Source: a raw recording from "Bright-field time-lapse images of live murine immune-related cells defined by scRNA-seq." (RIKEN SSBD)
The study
Single live mouse cells were filmed without labels, then isolated by an automated cell picker and profiled by single-cell RNA sequencing, which gave each cell its type. One set covers three cell lines (T cell, leukemia, hematopoietic progenitor); the other covers primary peripheral blood mononuclear cells (CD4+ T, CD8+ T and B cells).

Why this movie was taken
It is one of many recordings in a collection pairing label-free movies with sequencing-defined cell types, and was not chosen for any event. It shows one primary blood CD4+ T cell. No treatment, stimulus or control is recorded; medium, temperature and substrate are unknown. Greyscale bright field, Nikon Ti2-E inverted microscope, 20x objective, one focal plane; brightness is optical contrast and depends on focus, not a reporter. There are 30 frames, 1 min apart, 0 to 29 min. The single panel is a 32 x 32 µm crop, enlarged 4x (bicubic) to 0.08 µm per pixel; true sampling is 0.32 µm. Contrast is fixed; no frames were dropped or averaged. The crop appears re-centred on the cell in each frame (inferred), so travel across the dish cannot be read.

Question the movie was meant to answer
What do the outline, size, internal texture and optical contrast of this cell look like over 29 min, and do they change?

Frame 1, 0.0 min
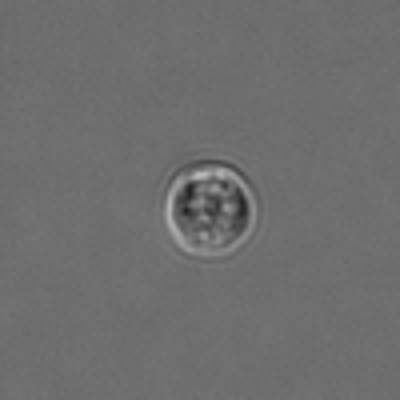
This CD4+ T cell is at rest in shape: it is nearly round, about 7 µm across, and has no leading lamella or trailing uropod. That is the size expected of a small, unactivated mouse blood lymphocyte, whereas activated T-cell blasts usually grow to 10 µm or more. In such cells a nucleus packed with condensed chromatin fills most of the volume, leaving a thin shell of cytoplasm with a few mitochondria and the centrosome. A contractile actin cortex, tied to the membrane by ERM proteins and carrying short microvilli, keeps the cell spherical in circulation. Chemokine or antigen-receptor signals can loosen that cortex and let the cell polarise, crawl or spread.

The coarse mottling inside probably comes mainly from chromatin clumps and overlying organelles, but without a label and with one focal plane I cannot assign individual spots. The smooth, unbroken margin, with no blebs, argues against overt apoptosis or lysis. The lower margin is slightly flattened, perhaps from uneven cortical tension.

With no stimulus recorded, the movie asks whether the cell holds this form for 29 min, or polarises, swells or deteriorates. Re-centring means that shape and texture, rather than travel, must provide the answer.

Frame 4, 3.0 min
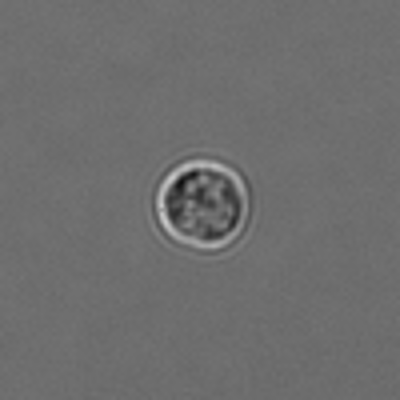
The T cell keeps its compact, unpolarised form, but its surface is not static: at 2 min one side becomes angular and pushes out a low, broad shoulder, and by 3 min the cell is nearly round again, with a shallow dent on the opposite side. One such change, with no build-up in a fixed direction, is a shape fluctuation and not the start of crawling. Probably actomyosin tension varies around the cortex, letting the margin bulge briefly before it is pulled back; a non-round cell turning over could look similar.

The interior mottling is rearranged at every minute. Condensed chromatin would not be expected to reorganise that fast, so the whole cell or its nucleus is probably rotating, with small focus shifts contributing. Whole-cell rotation would imply weak adhesion to the dish. The diameter stays near 7 µm, with no sign of swelling or spreading. The flattening noted at 0 min did not persist, so it was no stable feature.

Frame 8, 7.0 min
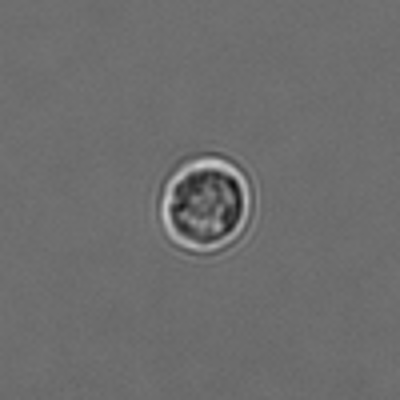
The T cell goes on deforming and re-rounding without settling on a front or a rear. It becomes angular at 4 min, with straightened sides meeting at blunt corners, is almost circular by 5 min, has a low peak on another side at 6 min, and is slightly oval at 7 min. A cell committing to migrate would be expected to keep one protruding side and form a uropod opposite it; here the position of the bulge changes from minute to minute. Local differences in cortical actomyosin tension could produce this, but so could a slightly irregular cell turning over, and one-minute sampling does not separate them.

The interior pattern again differs at each minute. The rim has been weaker on one side in every frame so far and nearly vanishes there at 4 min, returning at 5 min, while the dark band beneath the margin tends to lie on the brighter-rimmed side. A bias that stays put while the texture changes probably comes from uneven lighting, so a dark patch in the same place at 3 and 4 min does not show that the cell held its orientation. The diameter remains near 7 µm and the margin shows no blebs, spreading or swelling.

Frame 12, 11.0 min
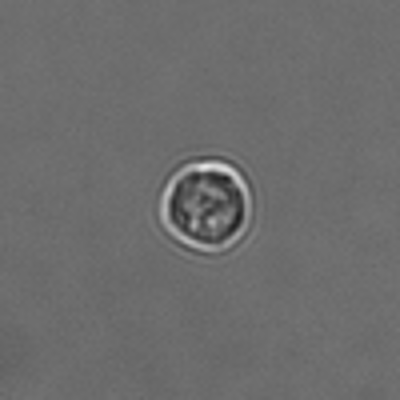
The T cell briefly becomes lopsided, then recovers a continuous margin, still without forming a front and rear. At 8 min the rim fades along one side next to a paler sector of the interior, and it stays weak there at 9 min, when a small dent also creases another part of the margin. By 10 min the dent is gone and the rim is stronger, and at 11 min the cell is angular, with one straightened side ending in a blunt corner. A cortex under tension would be expected to smooth out such a dent: in other work, naive human T cells deformed in a pipette regained their round shape in 1-2 min (PMC10225623). The pale sector may be a pocket of cytoplasm beside an off-centre nucleus, or a shallow bulge where the cortex relaxed.

The fading falls on the side where the rim has been weaker since the start and where it nearly vanished at 4 min. Uneven lighting probably sets this bias, with a tilt or bulge deepening it, so I cannot call it membrane damage. The dark band on the opposite side from 8 to 10 min could be part of the same bias and does not tell whether the cell kept its orientation. The diameter remains near 7 µm, with no sustained spreading or swelling.

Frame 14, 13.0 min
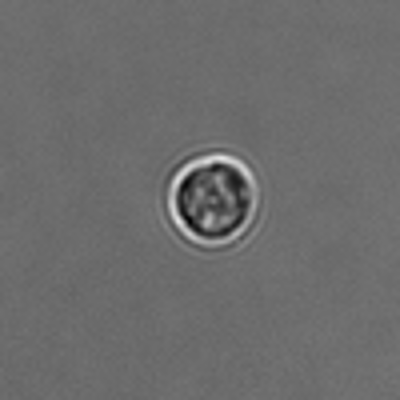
The T cell pulls in the blunt corner it had at 11 min and is nearly round by 12 min, with one slightly flattened side. By 13 min it has a new, very shallow shoulder and dent on the side away from the old corner. The corner lasted no more than a couple of minutes, so it did not become a leading edge. A cortex under tension that relaxes locally and then recovers would behave this way, though a small roll of an irregular cell remains possible.

At 13 min a darker, more continuous band lies beneath most of the margin, broken by a small pale gap where the rim is also weaker. This could be a thin pocket of cytoplasm beside the nucleus, but a slight focus change can also deepen such a band, so I do not read it as chromatin condensing. With the diameter still near 7 µm and the margin unbroken, the cell shows no spreading, swelling or blebbing.

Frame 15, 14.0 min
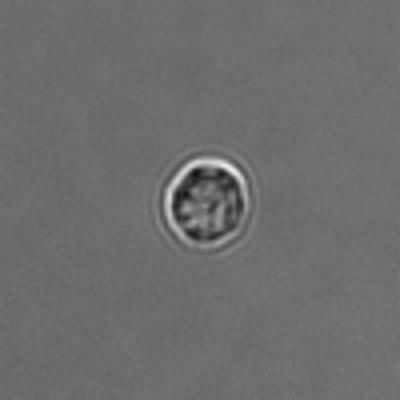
The T cell loses the shallow shoulder and dent of 13 min and becomes a blunt polygon, with straightened stretches on several sides and a slightly narrower, oval outline. This is the same kind of angular shape it took at 4 and 11 min, so it appears to be a recurring state and not a step toward a front and rear. A cortex whose actomyosin tension varies around the cell could flatten some stretches while others bow out. A small roll that presents a different profile of an irregular cell would look much the same.

The dark band beneath the margin has broken into separate patches with paler gaps, and the central mottling is rearranged. Chromatin condensing against the nuclear envelope, as in apoptosis, would be expected to persist or progress, so this supports reading the band as a passing effect of orientation or focus. The margin stays closed and the mean diameter is still about 7 µm, without blebs or spreading.

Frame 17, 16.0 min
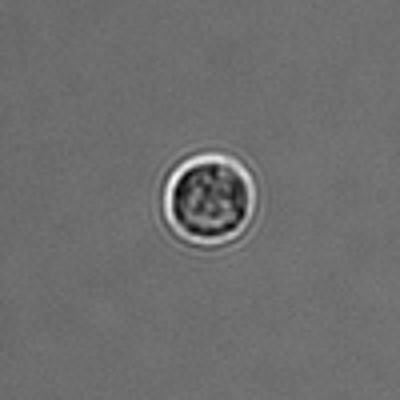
The T cell rounds up again: the straightened sides of 14 min are gone by 15 min, and it stays nearly circular at 16 min, with only a slight step in the margin beside a small pale pocket. The angular shape therefore lasted no more than about two minutes, as at 4 and 11 min. Cortical actomyosin tension evening out around the cell would restore a sphere this way, although a roll to a rounder profile could look the same.

The rim becomes about half again as bright between 14 and 15 min and is still strong at 16 min, well above its level in the first ten minutes. As the band beneath it darkens at the same time, the cell has probably changed height or focus; neither swelling nor a change in cell content is needed to explain it. That band is darkest on one side at 15 min and on a different side at 16 min. Chromatin condensing in apoptosis should not switch sides in a minute, so tilt, rotation or focus is the likelier cause. The pale pocket resembles the gap seen at 13 min and may be cytoplasm beside the nucleus, but I cannot tell whether it is the same structure. The diameter remains about 7 µm, without spreading, swelling or blebs.

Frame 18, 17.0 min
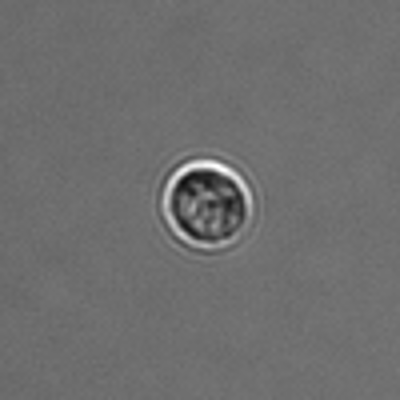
The T cell stays compact and nearly round for a third minute. One side is straightened and the neighbouring margin has lost much of its bright rim over a short arc, while the step and pale pocket of 16 min have gone. A pocket of cytoplasm held in place beside the nucleus would probably have remained visible, so the cell has either tilted, moving it out of view, or smoothed out a small surface irregularity as the cortex pulled it in.

The weak arc lies on the side that faded at 4 and 8 to 9 min and where the rim has been weaker than opposite it in every frame. An optical bias fixed in the field, probably uneven lighting, therefore explains most of the lopsidedness; a slight tilt or shallow bulge may deepen it now. Nothing protrudes or spills out there, so membrane damage is unlikely. The dark band under the margin, distinct a minute ago, is now thinner and displaced, which again argues against progressive chromatin condensation. The diameter is still about 7 µm, with no front, rear or spreading.

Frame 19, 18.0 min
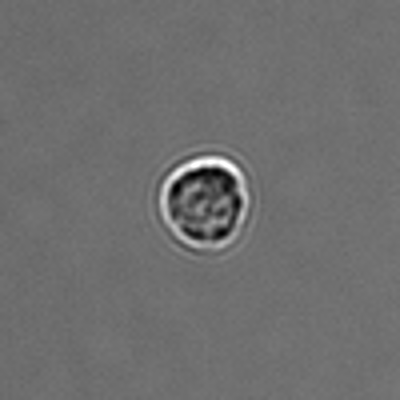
The T cell loses its near-round outline and forms a small notch, with a broad, rounded shoulder on one side of it and a low bump followed by a straighter flank on the other. A cortex that pulls in along one short stretch while its neighbours bow out would probably crease like this, although a surface fold brought into profile by a small roll would look similar. The notch resembles the step at 16 min, but I cannot tell whether it is the same feature.

The weak arc of rim seen at 17 min is continuous again but remains dimmer than the opposite side, as it has been throughout. The arc thus deepened and recovered within a minute on top of a constant optical bias, which gives no sign of membrane damage. The band beneath the margin is now darker and broken into blocks with pale gaps. Since it has thickened and faded before, focus or orientation explains it better than chromatin condensation. The cell is still about 7 µm across, and the shoulder is too broad and low to be called a bleb or a leading edge.

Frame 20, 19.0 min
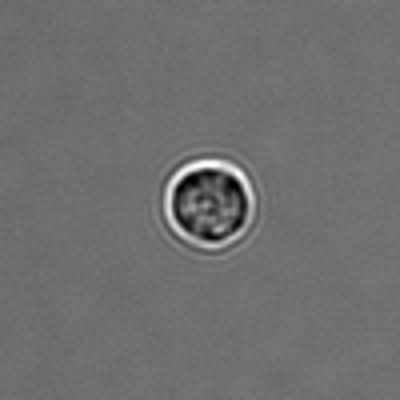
The T cell smooths out the notch of 18 min within a minute: the broad shoulder and low bump beside it are gone, and the outline is nearly circular apart from a blunt point between two slightly straightened stretches at another part of the margin. The crease was therefore as short-lived as the earlier corners and was not the start of a constriction or a uropod. A cortex whose tension evens out would erase it this way, but a roll that carries a surface fold out of profile would too.

The central mottling is rearranged again, and a compact pale spot now lies just inside the margin near the blunt point. It may be a small pocket of cytoplasm or a vesicle, though focus alone could produce it. The dark band beneath the margin has closed along the formerly notched side, which fits its earlier coming and going. The cell remains about 7 µm across, without blebs, swelling or spreading.

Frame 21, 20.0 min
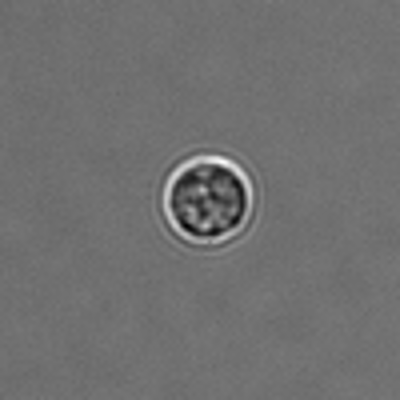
The T cell stays round and unpolarised. It has lost the blunt point of 19 min and is close to circular, with only slight straightening of the margin on that side, so the point was another feature lasting about a minute and not a growing protrusion. Cortical tension evening out would round it this way, as would a small roll.

The rim and the dark band beneath it are both fainter over much of the circumference, and the interior has gone from fine mottling to coarser pale and dark patches. Rim and interior changing together point to a small shift in focus or height more than to chromatin remodelling. A compact pale spot again lies just inside the same part of the margin, about 1 µm along from its earlier place. If it is the same vesicle or cytoplasmic pocket, the cell has turned slightly or the structure has moved, but I cannot confirm its identity.

A tiny nick in the rim nearby has nothing protruding from it and may be a small surface fold. The diameter is still about 7 µm.

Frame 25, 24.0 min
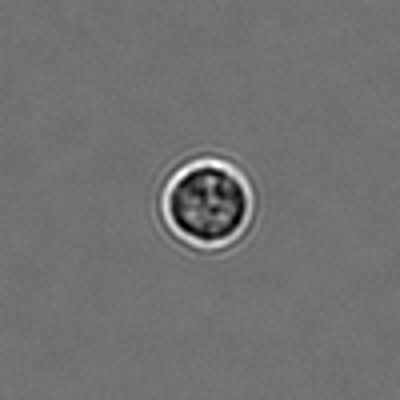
The T cell holds a nearly circular outline through 22 min, then flattens again. One flank straightens by 23 min, and a stretch on the same side is about as flat at 24 min, where it ends in a blunt corner. The flattening therefore appeared within a minute and lasted into the next frame, shifting slightly along the margin. Actomyosin tension in the cortex may have risen along that stretch, though a roll of an irregular cell would also fit. Nothing thins out or extends from the corner, so it is not a lamella. The nick at 20 min was gone a minute later, so it was no lasting lesion.

The interior mottling still changes every minute. The dark band beneath the margin is strongest on one side at 22 min and almost a full ring at 24 min. As the rim also brightens, focus or height is a likelier cause than chromatin condensation. The cell remains about 7 µm across, unpolarised and without blebs.

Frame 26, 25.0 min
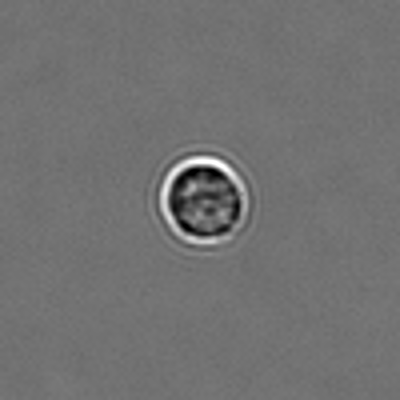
The T cell draws its blunt corner of 24 min back into a broader curve, while two flanks straighten, one beside the earlier flattening and one roughly across the cell from it. The margin between them loses much of its bright rim. The flattening of the last two minutes therefore did not lead to a polarised shape. Contraction spreading along the cortex could do this, as could a tilt.

Along the weak arc, the dark band beneath the margin has a pale gap, and a tiny nick, close to the limit of what can be resolved, interrupts the rim nearby. The arc lies on the side where the rim has been weaker since the start and faded most at 4, 8 to 9 and 17 min. With nothing protruding or spilling out, this constant bias plus a shallow bulge or tilt is likelier than membrane damage.

A dark spot lies just off the cell's centre, as at 24 min, while the mottling around it changes. Dark spots near the centre are common in this cell and can arise from focus, so the match does not show that one structure stayed in place or how far the cell turned. The diameter is still about 7 µm, without spreading or blebs.

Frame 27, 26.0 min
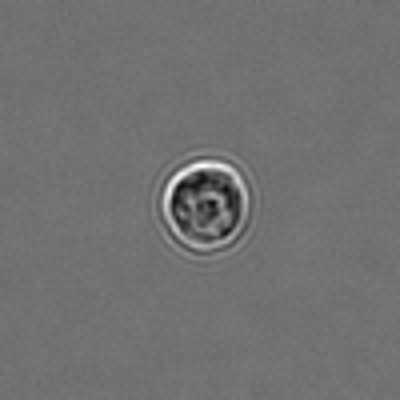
The T cell closes the gap in its rim and stays unpolarised: the nick of 25 min is gone and the margin is continuous, but the rim on that side is still thin, at about a third of the strength opposite. The weak arc has thus not really recovered; it remains part of the bias seen on this side throughout, which makes lighting with a small tilt likelier than membrane damage. The two straighter flanks of 25 min are in about the same places and less flat, so the cell is rounding up slowly along them. Easing cortical tension or a small roll could both do this.

The interior changes more than the outline. The dark band beneath the margin breaks into patches, and a pale, incomplete ring about 3 µm across surrounds a dark central patch. The rim dims overall at the same time, so a different focal level through the cell is likelier than chromatin or organelles reorganising this much in a minute. The ring could outline a chromatin clump or organelles overlying the nucleus, but I cannot assign it. The patch lies close to the off-centre dark spot of 25 min, but such spots often appear near the centre, so I cannot treat them as one structure. The mean diameter is at its smallest so far, only 2-3% below average, without blebs.

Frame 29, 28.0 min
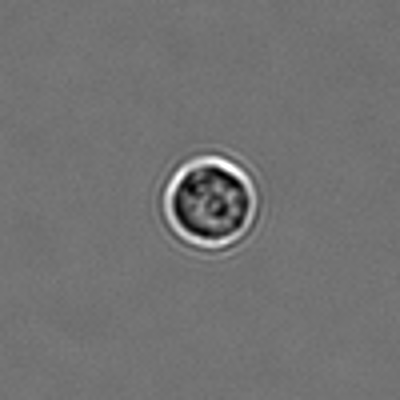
The T cell becomes nearly round by 27 min, with the rim still thin on its usual weak side, then turns angular again at 28 min, when one flank straightens and dips very slightly between two blunt corners. This flank lies near one of the straighter stretches of 25 and 26 min, so the same part of the margin has flattened again, but nothing protrudes or tapers there and no front or rear forms. Local contraction of the actomyosin cortex could pull that stretch in, or a small roll could bring a flatter face into profile.

The pale ring of 26 min is gone by 27 min, so it was probably not a stable nuclear outline. At 28 min a smaller dark ring with a pale centre, roughly 1.5 µm across, lies near the middle. It could be a vesicle, a chromatin clump or a nucleolus, but focus alone can make such a ring.

The diameter at 28 min is only 1-2% above that at 27 min and within the range already seen. As the rim also brightens and recovers on its weak side, and the band beneath it darkens, a focus change explains this and there is no swelling. The cell shows no blebs or spreading.

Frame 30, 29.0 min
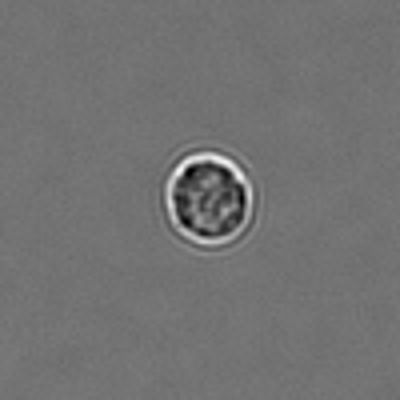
The T cell pulls its outline into a slight oval, about 5-10% longer than wide, and the dipped flank of 28 min bows out again, leaving only a small step in the margin at one end of it. Cortical tension shifting around the cell could do this, as could a small roll. The cell narrows slightly across one axis while its length barely changes, so its mean diameter is almost the same as at 28 min.

The dark ring near the centre has given way to short dark strokes, and the band beneath the margin has broken into patches. This weakens the reading of the ring as a stable vesicle or nucleolus and favours focus or tilt. A tiny nick in the rim, near the limit of resolution, has nothing protruding from it.

Over 29 min, this CD4+ T cell stays about 7 µm across, its diameter varying by only about 1%, and fluctuates in shape without polarising, spreading or blebbing. The faint background pattern slips past it by several micrometres in most minutes, so the re-centred cell probably shifts through the field. With no front or uropod, passive drift of a weakly held cell, or drift of the stage, is likelier than crawling. All this fits a resting lymphocyte, although shape alone cannot prove its activation state or long-term viability.

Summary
This CD4+ T cell behaves as a small sphere held by a contractile actin cortex, inside which, as known from other lymphocytes, a nucleus with dense chromatin fills most of the volume. It starts nearly round and about 7 µm across (0 min), and repeatedly deforms and recovers. A low shoulder appears at 2 min, angular outlines at 4, 11, 14 and 28 min, a small dent at 9 min, a notch at 18 min, and flattened flanks from 23 to 26 min. Near-round shapes return between them, as at 5, 12, 15-16, 20-22 and 27 min, and the cell ends slightly oval at 29 min. Some stretches of margin flatten for a few minutes or again later, but none grows into a protrusion, so the cell never establishes a front and a uropod. Changing cortical tension probably drives these fluctuations, although an irregular, weakly attached cell rocking or rolling could look similar. The background pattern slips past the cell by about 1-12 µm per minute, so it probably moves through the field; without polarity, passive or stage drift is likelier than crawling. The interior texture changes every minute. The rim is weaker on one side in every frame, most at 4, 8, 12, 14, 17 and 25-27 min.

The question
The movie answers the question partly. The outline is clear: compact, unblebbed and mostly round, with reversible angles and dents (0, 13, 18, 24 and 29 min). Size is the clearest answer: the diameter stays near 7 µm, varying by only about 1% around its mean, with no sustained growth and no swelling at 28 min. Internal texture does change, but its biological cause is unresolved because tilt, rotation, focus and organelle movement are mixed in one plane; patterns one minute apart match no better than patterns ten minutes apart. Optical contrast changes most: the rim strengthens about twofold from the first minutes to 15 min and then stays high but variable, while size hardly changes, probably because focus or cell height differs. The cell does not visibly polarise, spread or bleb, but this cannot prove its activation state or viability.

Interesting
1. Most dents and corners recover within about one to three minutes. Naive human T cells released from a pipette regain their round shape in 1-2 min (PMC10225623), so resting cortical tension could be enough for the recovery; the repeated new dents need another cause, such as local actomyosin contraction or rolling. I am moderately sure that the profile changes, but unsure that the cortex drives it. Imaging membrane and F-actin in 3D every few seconds, with and without blebbistatin, would separate deformation from rolling.

2. The interior loses its pattern within a minute, too fast for condensed chromatin to be expected to rearrange. Tumbling of the whole cell would explain this and would fit a loosely held cell, but focus shifts could too. Dark spots near the centre, as at 25 and 26 min, recur too often to be followed as one structure. Confidence is low. Labelling DNA and mitochondria and taking fast z-stacks would test whether cell, nucleus or organelles move.

3. The rim is always weaker on the same side of the field, even as the texture inside changes. A soft patch of cortex carried on a turning cell would be expected to move around, so uneven lighting is likelier, with tilt or shallow bulges deepening the fade at times. I am moderately confident. Rotating the dish under the same light would test this: an optical bias would stay fixed in the field, while a patch of the cell would turn with it.

